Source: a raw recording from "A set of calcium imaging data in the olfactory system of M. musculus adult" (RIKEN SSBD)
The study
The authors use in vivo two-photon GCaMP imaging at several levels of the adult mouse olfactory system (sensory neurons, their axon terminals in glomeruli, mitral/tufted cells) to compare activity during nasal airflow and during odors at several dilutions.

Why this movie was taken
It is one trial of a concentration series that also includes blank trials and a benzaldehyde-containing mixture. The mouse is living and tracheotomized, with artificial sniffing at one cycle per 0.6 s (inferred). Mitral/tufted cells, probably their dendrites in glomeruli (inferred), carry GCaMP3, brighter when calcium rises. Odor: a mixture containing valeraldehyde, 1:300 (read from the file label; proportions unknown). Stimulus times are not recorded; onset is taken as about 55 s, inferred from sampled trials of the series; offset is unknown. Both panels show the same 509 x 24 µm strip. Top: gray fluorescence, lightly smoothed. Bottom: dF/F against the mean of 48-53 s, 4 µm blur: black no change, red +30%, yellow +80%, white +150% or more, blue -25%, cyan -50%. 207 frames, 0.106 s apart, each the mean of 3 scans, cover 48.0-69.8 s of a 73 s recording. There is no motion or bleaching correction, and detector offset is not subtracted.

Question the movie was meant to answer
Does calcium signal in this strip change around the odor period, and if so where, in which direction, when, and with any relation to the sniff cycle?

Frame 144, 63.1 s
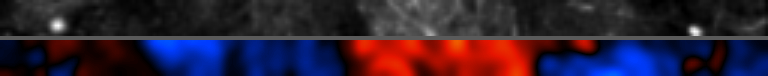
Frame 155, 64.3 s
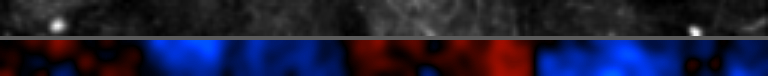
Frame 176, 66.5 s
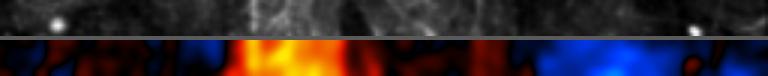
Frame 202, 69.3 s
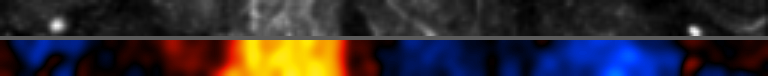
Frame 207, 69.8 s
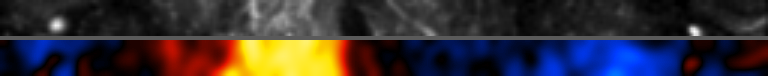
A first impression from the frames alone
A suppressed glomerulus re-ignites after probable odor offset and climbs sniff by sniff past its original response. Seen: after about 8 s at or below baseline without a clear beat, this glomerulus returns at 65.3-65.4 s. Its pulses, 0.6 s apart, reach about +10, +36, +60, +87, +103, +124, +132 and nearly +140%, against an original peak near +80%. The excitation stops at the glomerular border. GCaMP3 summation at this interval should level off after a few equal pulses, so growth over eight suggests that the drive itself grows (inference). A brief post-inhibitory rebound would normally shrink. Relief from adaptation or firing block in sensory axons as odor clears, or slow lifting of inhibition, could explain it; neither is shown. Offset is inferred from other trials of the series.

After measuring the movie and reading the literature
Silenced smell unit switches back on late
In one recording, a single odor-processing unit in a mouse's brain fired briefly when a strong smell began, went silent, and then switched back on about four seconds after the smell probably ended, growing breath by breath and peaking about a quarter second later in each breath than before.

What needs saying first: the tests that would settle the cause cannot be run here. No sensory terminals were imaged, odor was not recorded, and each condition has one trial in one mouse. The clear late return is seen in 1 of 3 strong-dose trials, with a weak start in a second.

The strip crosses several glomeruli, where sensory axons meet mitral/tufted dendrites. The first to respond (G2) fires for two sniffs and collapses. From 58 to 64.8 s its airflow beat falls to 0.01-0.07 of baseline while other tissue keeps beating. At 65.35 s it starts again. Eight pulses, one per 0.6 s sniff, climb from +11% to +137%, past the first peak of +82%. Motion is at most 0.3 um, no frames are spliced and saturation is negligible. The three-scan averaging leaves over five samples per sniff and cannot create this; offset and display scaling affect percentages, not timing or order. The excerpt ends at 69.8 s, so neither the decay nor a later return at 1:100 can be judged.

Two corrections to the reader: the left neighbour G1 also returns, weakly; and the pulses grow for about four sniffs, after which mainly the floor rises. Deconvolved drive grows over about seven sniffs if decay is 1 s or faster.

New: the late pulses come about a quarter second later in the sniff than the baseline beat, in G2 and G1, against two references, far beyond baseline scatter. Simulated growing pulses do not produce it. Bz 1:300 shows a similar shift as its weak return begins; G2 at Bz 1:8100 and in the blank does not.

Other trials: G2 collapses in 3 of 3 strong-dose trials and not at Bz 1:8100. It returns at 65 s (Val 1:300), near 68 s (Bz 1:300), or not by 69.8 s (Val 1:100).

My reading, about 50%, is block or deep adaptation of sensory neurons, followed by recovery as odor clears. Precedent exists for such silencing and for stronger input adaptation at high dose. Evidence against: G1 goes silent after odor at the weakest dose and does not return, and G4 loses its beat after odor without early collapse, so the silence has more than one route or another cause. Lifting of bulb inhibition, about 30%, has precedent in post-odor rebound of suppressed glomeruli; it is weakened because at 1:100 neighbours decay yet G2 stays silent. A weak second odor delivery remains possible.

The source paper could not be read; Figure 6/S6 may plot this trial. Adaptation at high dose and post-odor rebound are known. What was not found in the papers opened is one glomerulus that is excited, silenced and returns with growing, phase-shifted pulses.

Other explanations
1. Lifting of bulb inhibition or rebound of mitral/tufted cells (about 30%). For: G3 and G4 are active while G2 is silent, and G2 returns after they decline; other glomeruli also lose their beat after odor; print reports rebound of suppressed glomeruli. Against: in Val 1:100 G3 and G4 have half-fallen by 62.5 s yet G2 stays silent to the end; growth over seven cycles is unlike a brief rebound. Long inhibition is not excluded.
2. Second odor delivery or valve leak near 65 s (about 8%). Against: G3, G4 and the far strip show no response then; the Bz 1:300 return comes at another time. A dilute puff seen only by sensitive glomeruli is not excluded; the clear return is one trial.
3. Delayed mixture component or metabolite (about 7%). Would fit the phase shift; untested.
4. Motion, focus, saturation, display or averaging (below 2%).
5. Indicator summation of equal pulses as the whole climb (about 3%). Trough-to-peak rise triples over the first four pulses; the later climb depends on assumed decay.

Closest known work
Nearest: PMC13066794 (opened): mouse glomerular dendrite imaging; glomeruli suppressed during odor can rebound after it. Same: post-odor excitation of a suppressed glomerulus. Differs: ON and OFF glomeruli are nearly separate sets, odors are single compounds at fixed concentration, and it says dose dependence is untested. Left as new here: one glomerulus that fires first, is silenced, then returns with growing pulses at a shifted sniff phase.
- PMC7198493 (opened): sensory neurons lacking OMP burst, fall silent by depolarization, including to mechanical puffs, and recover. Same proposed mechanism; differs: mainly knockout neurons, cell recordings, no growing sniff-by-sniff return in the passages read.
- PMC8059884 (opened): glutamate input to mitral/tufted dendrites adapts more and loses inhalation coupling as concentration rises; input mirrors output suppression. Differs: no late return in the passages read. It cites Lecoq 2009 (not opened), on peripheral adaptation at high concentration.
- PMC3578271 (opened): offset and rebound responses in juxtaglomerular cells.
- PMC6045664 (opened): responses to strong odors truncated. PMC11908152 (opened): no match for offset or rebound words. PMC4585128 (abstract only): habituation reflects reduced peripheral input.

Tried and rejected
Frame repeats or splices: none. Motion: at most 0.45 px in the main movie; up to 1 px in Val 1:100, which shows no return. Saturation negligible. Equal-pulse summation alone: rejected for the early climb. Phase shift as an artefact of ramp, detrending or frame averaging: rejected by simulation, at most 10 deg. Phase shift as drift of one reference: rejected, same against two references. Strict confinement to one glomerulus: rejected, G1 also returns. Beat loss as a signature special to block: rejected, G1 and G4 lose theirs without early collapse. Phases where the beat is at noise level (Val 1:100; Bz 1:300 before 67 s) are not used. A check stopped on a numerical error at the blank movie; a check supplies the blank's phases (G2 within 20 deg of baseline, G1 up to 47 deg).

